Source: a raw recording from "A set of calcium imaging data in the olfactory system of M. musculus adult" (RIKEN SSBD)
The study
Two-photon GCaMP recordings in living mice from sensory neurons, their axon terminals in glomeruli, and mitral/tufted cells. The collection was made to compare activity during nasal airflow with activity during odors at several dilutions.

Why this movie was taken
It is one odor trial in a tracheotomized mouse with artificial sniffing, one cycle per 0.6 s (inferred). GCaMP3 (brighter when calcium rises) is in mitral/tufted cells; that these are dendrites in glomeruli is inferred. Odor: acetophenone 1:100 (from the file label), for 12 s; onset at about 55 s, so offset near 67 s, is inferred, not recorded. Both panels show the same 509 x 24 µm strip (0.66 µm per pixel, enlarged 3x). Top: gray fluorescence. Bottom: dF/F against the mean of 48-53 s; black no change, red +30%, yellow +80%, white +150% or more, blue -25%, cyan -50%. 264 frames, 0.106 s apart, each the mean of 3 scans, cover 48.0 to 75.9 s of an 81 s recording. The dF/F is blurred (4 µm); there is no detector-offset, motion or bleaching correction, so drift can mimic signal.

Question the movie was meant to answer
Does calcium in this strip change around the odor exposure, where, in which direction and with what timing, and does it follow the sniff cycle?

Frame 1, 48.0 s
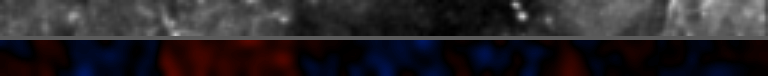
Mitral and tufted cells are the output neurons of the olfactory bulb. Each normally sends one apical dendrite into a single glomerulus, where its tuft receives glutamate from sensory axons that share one odorant receptor, while periglomerular and short-axon cells shape that input through inhibition. Spikes and synaptic drive let calcium into the tuft, and GCaMP3 brightens, although its slow kinetics smooth fast events. Nasal airflow alone can drive this circuit, because some sensory neurons respond to mechanical as well as chemical stimuli. With breathing diverted through the tracheotomy, the artificial sniff sets that airflow, and acetophenone will test which glomeruli are excited or suppressed on top of it.

For now the bulb is in its pre-odor state, but it is not silent. Two stretches of labelled neuropil, probably dendritic tufts, flank a dim zone. The part of this zone next to the first stretch is about twice as bright as the rest, so it may hold weakly labelled or out-of-focus tuft, while the darker remainder may be a vessel or unlabelled tissue. One stretch of tuft, about 90 µm long and beside the dim zone, sits some 6% above its own baseline while its neighbours are near or slightly below theirs. That width fits a single glomerulus, so its cells may be in the active phase of a sniff or firing spontaneously. One frame cannot separate these, and the dim zone's low brightness makes its dF/F less reliable.

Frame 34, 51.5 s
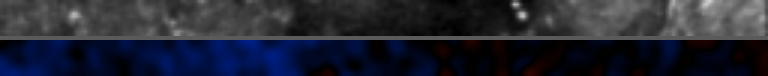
Before any odor, the mitral/tufted tufts on one side of the dim zone pulse once per sniff, so nasal airflow itself is probably driving them. The outer end peaks near 48.6, 49.3, 49.9, 50.4 and 51.1 s, and the 90 µm stretch keeps nearly the same beat, each swinging by about 10% of resting fluorescence; the 60 µm tuft between them pulses less regularly, by about 6%. That 0.6 s interval matches the inferred sniff. Airflow opens mechanically sensitive channels in some sensory neurons, and traces of room odor could add to it; either would reach the tufts as a volley of glutamate each cycle.

A small slow sag, from about 3-5% above the mean near 49 s to 2-4% below it near 51 s, rides under the pulses in the outer end and the 90 µm stretch. It may reflect a slow change in network state.

The tufts across the dim zone pulse by only 2-3%, so receptor identity probably decides which glomeruli feel the airflow. The sharp border of the 90 µm stretch supports a single glomerulus, and the strip holds still to about 0.1 µm, so movement with the sniff is an unlikely cause.

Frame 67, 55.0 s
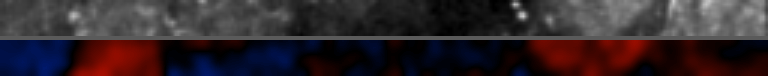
Two separate groups of mitral/tufted tufts become active near the inferred odor onset, probably the first acetophenone response, on top of an airflow rhythm that has not stopped. Until then the outer end and the 90 µm stretch keep pulsing every 0.6 s, most recently near 54.1 and 54.7 s, and the weak rise of the 60 µm tuft near 54.3 s falls on that beat. At 55.0 s the pattern breaks. The 60 µm tuft jumps from about 5% below baseline to 15% above it within 0.1 s, and across the dim zone an 80 µm tuft climbs to about 10%. Both do so well before the next airflow peak, due near 55.4 s. The farthest tuft rises only weakly.

Each active patch matches a glomerulus in size, and the first ends abruptly against neighbours that stay near or below baseline. This favours receptor-specific sensory input; the 90 µm stretch and the outer end, which follow airflow most strongly, do not join. Bright puncta hold still, so movement is an unlikely cause.

The quiet neighbours are near the low point of their airflow cycle, so suppression of them is not yet shown. Onset was not recorded.

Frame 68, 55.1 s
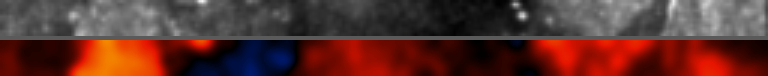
The mitral/tufted tufts now enter a steep, widespread calcium rise. Within about 0.1 s, a sixth of a sniff, the 60 µm tuft climbs from about 15% to 45% above baseline. This speed suggests a synchronous volley of sensory glutamate, probably carried by one sniff of odor, that drives spikes and calcium entry together. Across the dim zone, the 80 µm tuft more than doubles its rise, to nearly 25%, and the inner part of the farthest tuft catches up at about 20%, with a hotter patch near 30%. Its lag could reflect weaker or later receptor input. The outer end beyond the 60 µm tuft turns upward too.

The 90 µm stretch still does not join as a whole: its part nearest the dim zone stays below baseline, while a small spot at its opposite end rises. This contrast argues against uniform brightening, but cannot separate weak excitation from lateral inhibition by periglomerular or short-axon cells. The brighter part of the dim zone rises by about 16% while its dark remainder barely changes, so weakly labelled or out-of-focus dendrites there are probably responding. One rise cannot show how the odor response follows the sniff.

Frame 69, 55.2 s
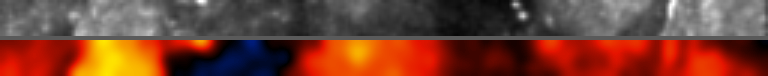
A weakly labelled glomerulus inside the dim zone now joins the odor response. About 95 µm of this tissue, bordering the 90 µm stretch, jumps within 0.1 s from roughly 15% to just over 40% above baseline, with a hotter core near 55%. It also brightens in raw fluorescence, while the darker remainder of the dim zone rises by under 10%. That confined shape suggests a real tuft with little resting GCaMP3 or lying partly out of focus; its low baseline makes the exact size of the change less certain.

The 60 µm tuft climbs further, to about 65%, and the outer end on its far side reaches about 23%. Across the dim zone the 80 µm tuft has stopped gaining, whereas the inner part of the farthest tuft is still rising, to nearly 30%, and its outer edge lags near 12%. Glomeruli therefore differ in timing, probably through receptor sensitivity and local inhibition. The part of the 90 µm stretch nearest the dim zone stays below baseline between rising neighbours, which is compatible with lateral inhibition but does not prove it.

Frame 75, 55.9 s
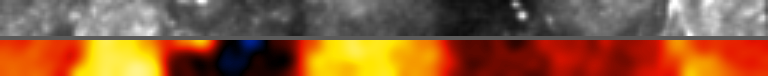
Each glomerulus now shapes the sniff rhythm in its own way as odor input builds. The mitral/tufted tuft in the dim zone peaks near 55% at 55.3-55.4 s, falls to about 42% by 55.6 s and climbs to about 75% at 55.9 s, one 0.6 s sniff apart, so a second volley of sensory input probably arrived. The outer end beyond the 60 µm tuft does the same. The 60 µm tuft pulses too, but more shallowly: it dips only from about 84 to 79% at 55.5 s before reaching 94% at 55.7 s. Calcium or input there outlasts much of each sniff.

The farthest tuft splits in two. Its outer edge joins only at 55.4 s, peaks near 55.5 s and eases by 55.9 s, about a quarter of a cycle or more behind the dim-zone tuft; later receptor activation or delayed release from inhibition could explain this. Its inner part, with a branching bright process, climbs smoothly past 50%, so it may be a separate glomerulus or dendrite.

The 90 µm stretch misses the airflow pulse it should have shown near 55.4 s: its part nearest the dim zone sinks to 12% below baseline by 55.6 s, then recovers with its neighbours' second rise. A skipped pulse points to inhibition or lost input rather than simple indifference to odor, although light spilling over from those neighbours could add to the recovery.

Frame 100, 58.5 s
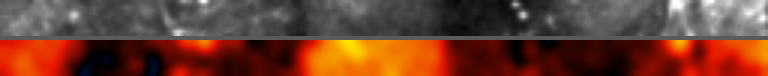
The glomeruli now part ways: one abandons its response while others keep following the sniff. Mitral/tufted tufts in the 60 µm glomerulus step down with each cycle, their pulses peaking near 79% at 56.4 s, 51% at 57.0 s, 33% at 57.6 s and 17% at 58.2 s, and reach baseline by 58.5 s with raw fluorescence dimming too. Neighbours remain active, so general odor loss is unlikely; receptor adaptation, depressed release from sensory terminals or growing local inhibition could explain it. The 80 µm tuft also sinks, from about 20% to 7%. The branching process in the inner farthest tuft climbs to nearly 70% at 56.7 s, then decays slowly with little sniff pulse.

The dim-zone tuft persists, peaking every 0.6 s at 70-78% and falling to about 45-55% between, as at 56.2 and 58.1 s. This makes sniff-rate volleys of sensory input the likely driver. The farthest tuft's outer edge keeps the same beat but peaks 0.15-0.2 s later, so it is often high as the dim-zone tuft falls.

The 90 µm stretch pulses again on its pre-odor timing, and its peaks grow from about 11% at 56.0-57.1 s to 20% at 57.8 and 58.4 s. Excitation is overtaking whatever held it down, though neighbours' light may contribute.

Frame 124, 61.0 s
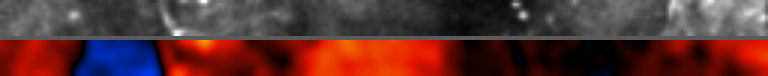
The 60 µm glomerulus goes from losing its odor response to active-looking suppression. Its mitral/tufted tuft slips below baseline from about 59.1 s, is 11% down by 59.8 s and about 15% down at 61.0 s, with raw fluorescence dimmer too. The drop is gradual, ends sharply at its neighbours, which argues against bleaching or movement, and persists across sniff phases. Because this tuft also followed airflow before odor, losing that input could by itself lower its resting calcium; lateral inhibition or after-hyperpolarization are alternatives. In other recordings, calcium suppression in these cells nearly always came with reduced glutamate signal, which favours lost input [PMC8059884].

The 90 µm stretch has become clearly excited: its pulses peak at 30-40% in every sniff from 58.9 s and fall to about 11-16% between, in step with the dim-zone tuft and outer end. Its peaks keep their pre-odor timing but are now about twice as tall and ride on a raised floor, so odor drive has probably been added to its airflow input, although spillover light remains possible. The farthest tuft's outer edge peaks 0.15 s or so later, so it is stronger as they sink. The 80 µm tuft stays near 5% above baseline.

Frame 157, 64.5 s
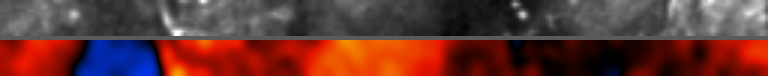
The odor response has settled into a stable pattern in which each glomerulus keeps its own sign. The mitral/tufted tuft in the 60 µm glomerulus stays 12-17% below baseline throughout, with the same sharp borders and only a 3-4% ripple at the sniff rate, which may be residual input or neighbours' light. Suppression lasting nearly 5 s makes a brief after-hyperpolarization less likely than ongoing inhibition or lost airflow-driven input.

The dim-zone tuft swings between about 35 and 60% in every sniff, its peaks easing only slightly, so its excitation shows little further adaptation. The 80 µm tuft remains within a few percent of rest, and the farthest tuft's outer edge pulses between about 16 and 34%, still lagging.

The 90 µm stretch rises to 33-42% and falls to 11-20% in each 0.6 s cycle, keeping time with the dim-zone tuft and outer end. Sensory volleys arriving once per sniff therefore explain its changes here without any slower shift in network state. The regularity also suggests that odor delivery is steady.

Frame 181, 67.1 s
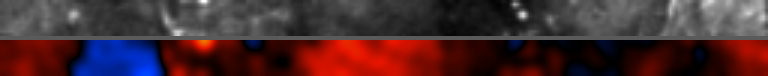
The odor-excited mitral/tufted tufts still pulse with the sniff. The dim-zone tuft peaks at about 53-57% and falls to 32-34% in each cycle, with highs near 65.0, 65.5, 66.1 and 66.8 s, and the outer end and 90 µm stretch follow. The rhythm keeps a 0.6 s period through the whole odor plateau, which makes sniff-locked sensory input the best explanation. The 90 µm stretch's own processes brighten and dim in raw fluorescence, so spillover alone is unlikely.

The farthest tuft's outer edge peaks about 0.15 s later, as at 66.2 s, and is low at 66.7 s. That is a lag of a quarter of a sniff, not strict opposition, and could reflect a later-responding receptor or slower local circuit.

The 60 µm tuft remains about 15% below baseline, which suggests tonic suppression or lost drive, and the 80 µm tuft remains near rest. At 67.1 s the dim-zone tuft is down to about 25%, slightly deeper than its plateau troughs, and the outer end and 90 µm stretch also sit a little below theirs. The dip falls where a trough is due and at the inferred odor offset, so it may hold the first loss of odor but does not yet prove it.

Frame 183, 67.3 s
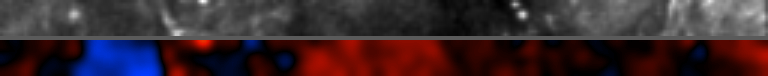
The odor-driven input now seems to be failing, the first clear sign that acetophenone is leaving. The dim-zone mitral/tufted tuft continues down from about 25% above baseline to 18% and then 15%, well below the 32-34% troughs of the plateau. By the 0.6 s rhythm, with high points near 66.1 and 66.8 s, it should be climbing again by 67.3 s, so a sniff volley appears weak or missing. The fall matches the inferred offset, but sniff timing was not recorded.

The outer end and the 90 µm stretch sink together to near baseline, with patches slightly below, so the loss is shared among the odor-excited glomeruli. Fading sensory glutamate probably explains this, with slow GCaMP3 decay prolonging the remaining signal.

The 60 µm tuft stays about 17% down: its suppression has not lifted and is if anything slightly deeper, perhaps because inhibition or calcium recovery lags, or because a last trace of odor drive or neighbours' light has gone. The farthest tuft's outer edge remains modestly active, consistent with its later timing.

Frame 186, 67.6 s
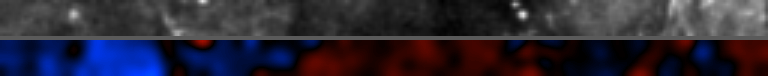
The odor-excited mitral/tufted tufts are shutting down together, and no new sniff volley interrupts the fall. The dim-zone tuft slides steadily from about 15% to 6% above baseline, and the interval passes the high point expected near 67.3 s without a rebound. That strengthens the case for odor withdrawal over an ordinary trough. The smooth decline probably reflects calcium clearance and slow GCaMP3 decay after sensory glutamate release drops.

The outer end and the 90 µm stretch cross below baseline near 67.4 s and reach about 9% and 5% down. Before odor both dipped about this far in each airflow trough, but they rose again within a sniff. Their airflow pulse is missing here along with the odor response, so a shared pause in drive, adaptation of the sensory neurons or mild post-odor inhibition is possible.

The 60 µm tuft settles nearly 20% down, so its suppression outlasts its neighbours' excitation so far. This weakens the idea that it needs their continuing strong activity, although inhibition may fade slowly. The farthest tuft's outer edge weakens too.

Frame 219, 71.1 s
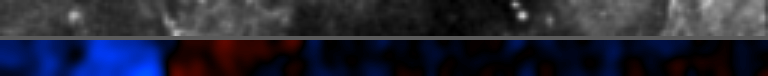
The odor-excited mitral/tufted tufts finish returning to rest, while the 60 µm glomerulus remains suppressed. The dim-zone tuft reaches baseline by about 68.5 s and then stays 2-4% below it, as expected once odor-driven glutamate release stops and the GCaMP3 calcium signal decays; there is no afterdischarge.

The 60 µm tuft stays 20% down, about 4 s past the inferred offset, with the same sharp border. Suppression therefore no longer needs its neighbours' odor excitation. It also shows no sniff pulse now, although it pulsed by about 6% before odor, so adapted sensory neurons that no longer respond to airflow, or lingering inhibition, are plausible.

Airflow-timed activity is meanwhile returning next door. The outer end sinks to about 15% below baseline near 69.4 s, almost flat, then recovers slowly with weak 0.6 s pulses of 3-4%, about a third of their pre-odor size. The 90 µm stretch climbs from 8% down at 68.3 s to baseline and resumes small pulses, reaching about 5% at 71.0 s. Recovery from adaptation or from post-odor inhibition would fit. In the farthest tuft one thin process flickers up by 5-8% around 69 s and fades by 70.3 s.

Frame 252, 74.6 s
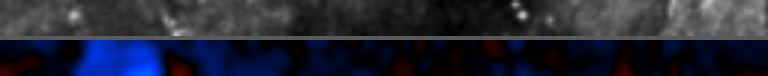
Airflow-timed pulsing grows back in the outer end, while the mitral/tufted tuft in the 60 µm glomerulus stays suppressed. The outer end pulses every 0.6 s, its peaks climbing from 7% below baseline at 71.6 s to about 3% above it at 74.5 s and its swing recovering to nearly its pre-odor size. Its sensory input or excitability is probably recovering from the odor. The 60 µm tuft holds 20% below baseline with no recovery and no sniff pulse, more than 7 s past the inferred offset. This split argues against a bleaching or focus change shared across that side. Lasting inhibition, lost airflow-driven input or an intrinsic change in calcium or excitability remains plausible; the recording cannot separate them.

The 90 µm stretch peaks at about 9% at 71.7 s and 4% at 72.2 s, on the airflow beat, then sags to about 6% below baseline near 73.0 s and pulses only weakly. Its drive therefore waxes and wanes over seconds, as it did before odor. A small spot at its border with the suppressed tuft reaches about 15% at 72.2 s beside a brightly labelled process, so a local dendrite may be active. The dim-zone tuft and the tufts beyond it show only flicker near baseline, so this is not a renewed odor response.

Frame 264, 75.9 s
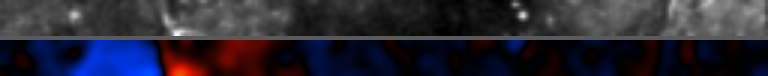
Mitral/tufted tufts on one side of the dim zone keep pulsing at the sniff rate without odor, probably driven by airflow alone. The outer end is low at 74.8 and 75.5 s and raised at 75.1 and 75.7 s, swinging by about 10% as before odor. The 90 µm stretch shares both lows and peaks slightly later, at about 6% near 75.2 s and 8% by 75.8-75.9 s, so its weakened pulse is picking up again. Both therefore return to the airflow rhythm that the odor had overridden.

The border spot pulses too, to about 25% on average at 75.9 s and more at its core. Its bright process could shift with each sniff, but the strip as a whole moves by less than 0.1 µm at that rate, so a locally active dendrite is more likely.

The 60 µm tuft stays 20% down without a visible pulse, almost 9 s past the inferred offset. Because airflow-timed activity persists next door, and this tuft had pulsed before odor, a general loss of airflow is unlikely; lasting inhibition, adaptation of its own sensory input or an intrinsic change remain possible. The dim-zone tuft and those beyond it only flicker, so pulsing is glomerulus-specific.

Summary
Mitral/tufted cells gather receptor-specific sensory input in glomeruli, where local inhibition shapes their firing; GCaMP3 reports the resulting calcium slowly. Before odor, the outer end and the 90 µm stretch already pulsed every 0.6 s by about 10%, and the 60 µm tuft by about 6%, probably with airflow. Calcium rose in several glomerulus-sized patches from 55.0 s. The dim-zone tuft kept responding, swinging between about 35 and 60% with each sniff. The 60 µm tuft reached about 94% at 55.7 s, stepped down to baseline by 58.5 s and was 11% below it by 59.8 s. The 90 µm stretch first missed a pulse, then grew excited from about 57.8 s. From 67.1 s the excited tufts declined without another pulse, and the dim-zone tuft was at rest by 68.5 s. The 60 µm tuft stayed 20% down and pulseless to the end, while its neighbours' airflow pulses returned, weak from about 69 s and nearly full size in the outer end by 74 s. Receptor input probably sets which glomeruli respond, while adaptation and inhibition may set how long.

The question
Calcium clearly changes around the odor: most of the strip rises by 55.2 s, and excitation collapses by 67.6 s, close to the inferred onset and offset. Direction differs by place: during the plateau the dim-zone tuft, outer end and 90 µm stretch are excited while the 60 µm tuft is suppressed. Activity follows a 0.60 s cycle, the inferred sniff, before and during odor in the outer end and 90 µm stretch, and in the dim-zone tuft mainly during odor; the farthest tuft's outer edge lags by about 0.15 s. Three further trials of this field repeat the pattern. Sniff timing was not recorded, and without an odorless control acetophenone cannot be proved as the cause.

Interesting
1. The 60 µm glomerulus switches from strong excitation to suppression lasting more than 8 s past the inferred offset, and loses the airflow pulse it had before odor. I am confident of this, since all four trials show it. Adapted sensory input is a leading guess: after longer odor exposures, reduced glomerular responses were traced to sensory neurons [PMC4585128], and suppression in these cells usually accompanies reduced glutamate [PMC8059884]. Lasting inhibition or lower intrinsic excitability remain possible. Longer recordings, presynaptic imaging and GABA receptor block would help separate these.

2. The 90 µm stretch loses an airflow pulse as its neighbours ignite, then its pulses return on their old timing and grow to twice their height. Early inhibition may give way to slower odor drive, but spillover light makes me only moderately confident of the cause. Several dilutions and glutamate imaging could test this.

3. Glomeruli differ in how they follow airflow without odor: strong in the outer end and 90 µm stretch, faint in the dim-zone tuft and beyond. After odor the outer end's pulses shrink to about a third, then recover over some 5 s. I am confident of the rhythm but not of its origin, since mechanical drive and traces of room odor look alike. Recording the sniff signal and stopping or changing the airflow would test it.

